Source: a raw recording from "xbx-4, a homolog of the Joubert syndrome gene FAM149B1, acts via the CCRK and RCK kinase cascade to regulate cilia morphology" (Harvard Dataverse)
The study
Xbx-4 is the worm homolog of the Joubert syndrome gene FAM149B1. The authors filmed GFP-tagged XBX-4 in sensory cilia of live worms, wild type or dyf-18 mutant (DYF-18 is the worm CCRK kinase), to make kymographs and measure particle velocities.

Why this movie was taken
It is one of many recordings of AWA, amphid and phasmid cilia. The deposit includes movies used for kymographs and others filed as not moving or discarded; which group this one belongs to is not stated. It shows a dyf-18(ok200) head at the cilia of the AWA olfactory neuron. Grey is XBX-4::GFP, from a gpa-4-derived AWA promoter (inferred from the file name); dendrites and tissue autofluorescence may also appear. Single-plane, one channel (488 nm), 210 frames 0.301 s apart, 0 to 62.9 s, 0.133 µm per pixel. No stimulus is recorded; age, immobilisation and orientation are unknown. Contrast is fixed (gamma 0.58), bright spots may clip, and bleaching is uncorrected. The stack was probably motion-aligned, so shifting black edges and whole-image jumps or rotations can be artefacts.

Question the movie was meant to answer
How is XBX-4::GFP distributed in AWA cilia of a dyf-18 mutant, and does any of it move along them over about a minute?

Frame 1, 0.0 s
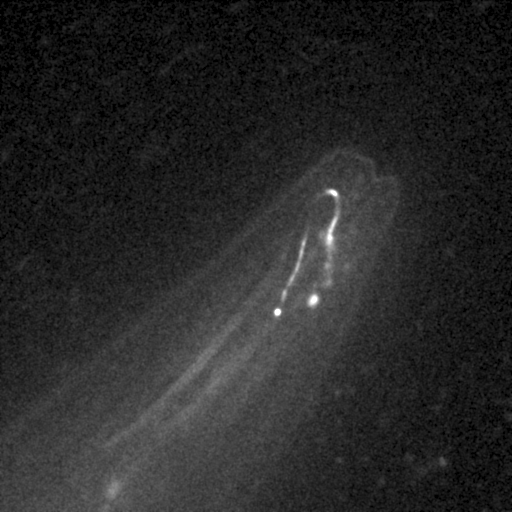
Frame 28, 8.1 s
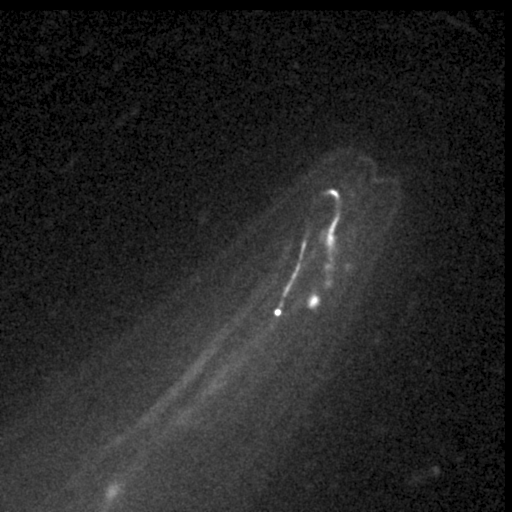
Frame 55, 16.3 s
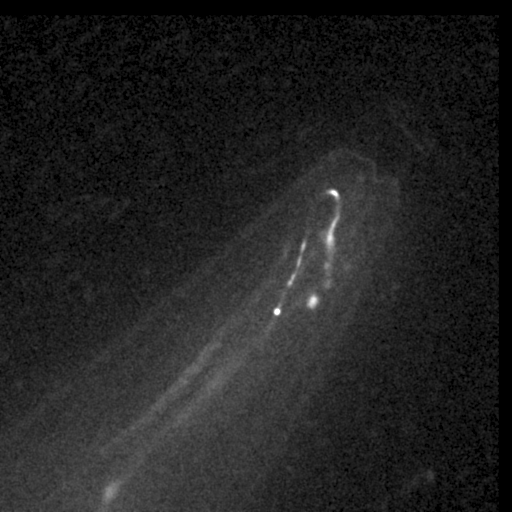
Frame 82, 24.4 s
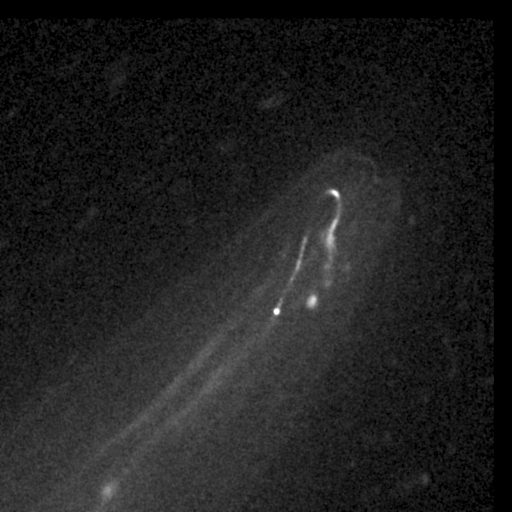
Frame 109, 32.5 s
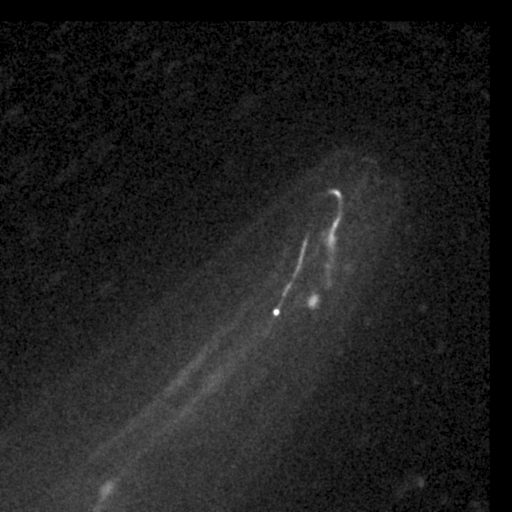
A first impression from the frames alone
XBX-4 traffic in the slender arm looks one-way, with no resolvable return stream. Beads move repeatedly from the nose end to the compact spot for the whole minute, and no comparable opposite stream was found. IFT is normally bidirectional. XBX-4 may therefore ride mainly on anterograde trains and come back as dim, dispersed or diffusing protein, or DYF-18 loss may impair its return. Another dyf-18 recording in the deposit shows a few returning trains, so the bias may be strong without being absolute. The explanation is inference.

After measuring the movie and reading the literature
Mostly outward ciliary traffic, perhaps rare fast returns
In one arm of a mutant worm's smell-sensing cilium, about 30 tagged particles a minute stream one way, while only two or three dim, faster ones appear to come back, so the traffic is lopsided but probably not strictly one-way.

The test this claim most needs, a comparison with wild-type cilia, could not be run: neither of the two wild-type movies contains resolvable trains. An IFT or dynein marker is also absent. What follows describes two arms in two dyf-18 animals, and no cause.

In the main movie's slender arm, beads of XBX-4::GFP move towards the compact spot throughout the minute, 29-37 crossings at any point. Power favours that direction about tenfold, against 0.8-1.3 after shuffling frames. This part of the observation is solid. Movement does not end at the spot, however, but continues beyond it.

Strictly one-way is probably too strong. After direction filtering, two faint events at about 3 um/s, near 21 and 41 s, pass a noise threshold at two speeds, and a third near 51 s passes at one. Away-going power in the fast band exceeds every shuffle (2.84; maximum 1.82), while two non-arm lines and forward-only simulations are symmetric. Against this, blanking four short windows removes the excess, one of three time segments is not significant, and neither half of the arm shows it alone. One of the events was only level with the null in some tests.

The returns gain credibility from dyf-18_014, whose folded cilium carries 24 outward and 4 return peaks above threshold, with long return tracks at 2.1-2.9 um/s. Its inner loop shows no such excess. Fast trains blur within a frame: injected ones were recovered in only 2/8 to 3/8 trials, so more may be hidden.

I take movement towards the spot as anterograde, because hook tracks climb to the nose and speed broadly rises along the path. The fold is inferred; cross-correlation did not prove continuity, and the 014 stalk gives no direction.

Could processing have made this? Motion alignment, smoothing and fixed contrast cannot create beads moving about 10 um past a steady spot. They could matter for the faint returns: clipping, bleaching, a single focal plane and a brightness step in the hook at 48.5 s are concerns. Movie 014 also averages three raw frames and has brightness steps near 13 and 47 s, though a step does not produce sloping tracks.

The nearest paper opened, PMC5331336, found retrograde dynein trains at about 1.7 um/s, more frequent than anterograde. Rarer, apparently faster XBX-4 returns are what remains possibly new. The source paper could not be opened; its record lists particle velocities. I rate this an ordinary, lopsided case of known transport.

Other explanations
1. Truly one-way carriage with diffusive return. For: 10:1 directional power; null fast band once four windows are blanked; null in each half. Against: whole-arm excess 2.84 (shuffle maximum 1.82), two events passing at two speeds, returns in the 014 arm. About 15%. Diffusion as an added route is untested.
2. DYF-18 loss impairs return. For: CCRK knock-out human cells accumulate IFT proteins at bulged tips (PMC8500422). The needed test, a wild-type cilium with resolvable trains, cannot be run: 0 of 2 wild-type movies qualify. About 15%, untested.
3. Spot is the base and motion is retrograde. For: compact spot, dim line beyond it towards dendrite-like tracks, continuity of the fold unproved. Against: hook direction, beads passing the spot, U-shaped 014. About 20%.
4. Return streaks are noise, flicker or aliasing. For: 2-3 events of a few frames each, one just after a brightness step in the hook at about 48.5 s. Against: non-arm lines and shuffles symmetric; outward motion would need over 2.8 um/s to alias into the band used (inference). About 25% for the main movie, about 3% for 014.
5. Returns are as numerous but too dim or fast to see. Injection recovery of 2/8 to 3/8 means this is not excluded; simulation with 40 returns of equal brightness gave ratios of 6.6 or more, so equal numbers at equal brightness are disfavoured. About 25%, compatible with the best explanation.
6. Speed gradient from foreshortening: cannot be excluded in a single plane.

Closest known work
Nearest opened: PMC5331336 (passages), IFT dynein in C. elegans phasmid cilia. Same: Fourier-filtered two-way kymographs, retrograde trains at about 1.7 um/s. Differs: there retrograde trains are more frequent and fluxes balance; here, for XBX-4 in two dyf-18 AWA arms, returns are rarer and appear faster. That count difference is all that is left as possibly new, and cell type, cargo and genotype are confounded.
PMC8500422 (opened at passages): CCRK knock-out human cells, IFT proteins at bulged tips. Same kinase; fixed-distribution result, no XBX-4 train counts seen.
PMC9391949 (opened at passages): DYF-18/DYF-5 and AWA shape; supports elongation, no transport result seen.
PMC11593760 (opened at passages): OSM-6 IFT; AWA scored only in the proximal stalk; no XBX-4 seen.
PMC3112216 (not opened, abstract only): retrograde IFT dynein in worm cilia.
PMC8692433: source, could not be opened.

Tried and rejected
Line-score search before direction filtering: contaminated by crossing outward trains (reverse max 0.76); its injection test recovered nothing, so discarded.
Hook-to-arm cross-correlation: lags of 2.4, 16.6, -14.4 and 13.5 s, near null; continuity not shown.
Pre- to post-spot correlation: r 0.47 exceeds the 95% null (0.22-0.24) but about equals the null maximum (0.47-0.51).
Tip accumulation at the spot: rejected; single peak values rose, integrated brightness fell from 10,560 to 7,489, pixels clip.
Wild-type 070 and 047, dyf-18_017 and _040: no resolved tracks; silence is not evidence. 040 jumps at about 12.5 s. One wild-type line (047 lower) gave 1.45 against a shuffle limit of 1.26, but no resolvable speed, so not used.
014 inner loop: no return excess (0.49). Main-arm halves: null.

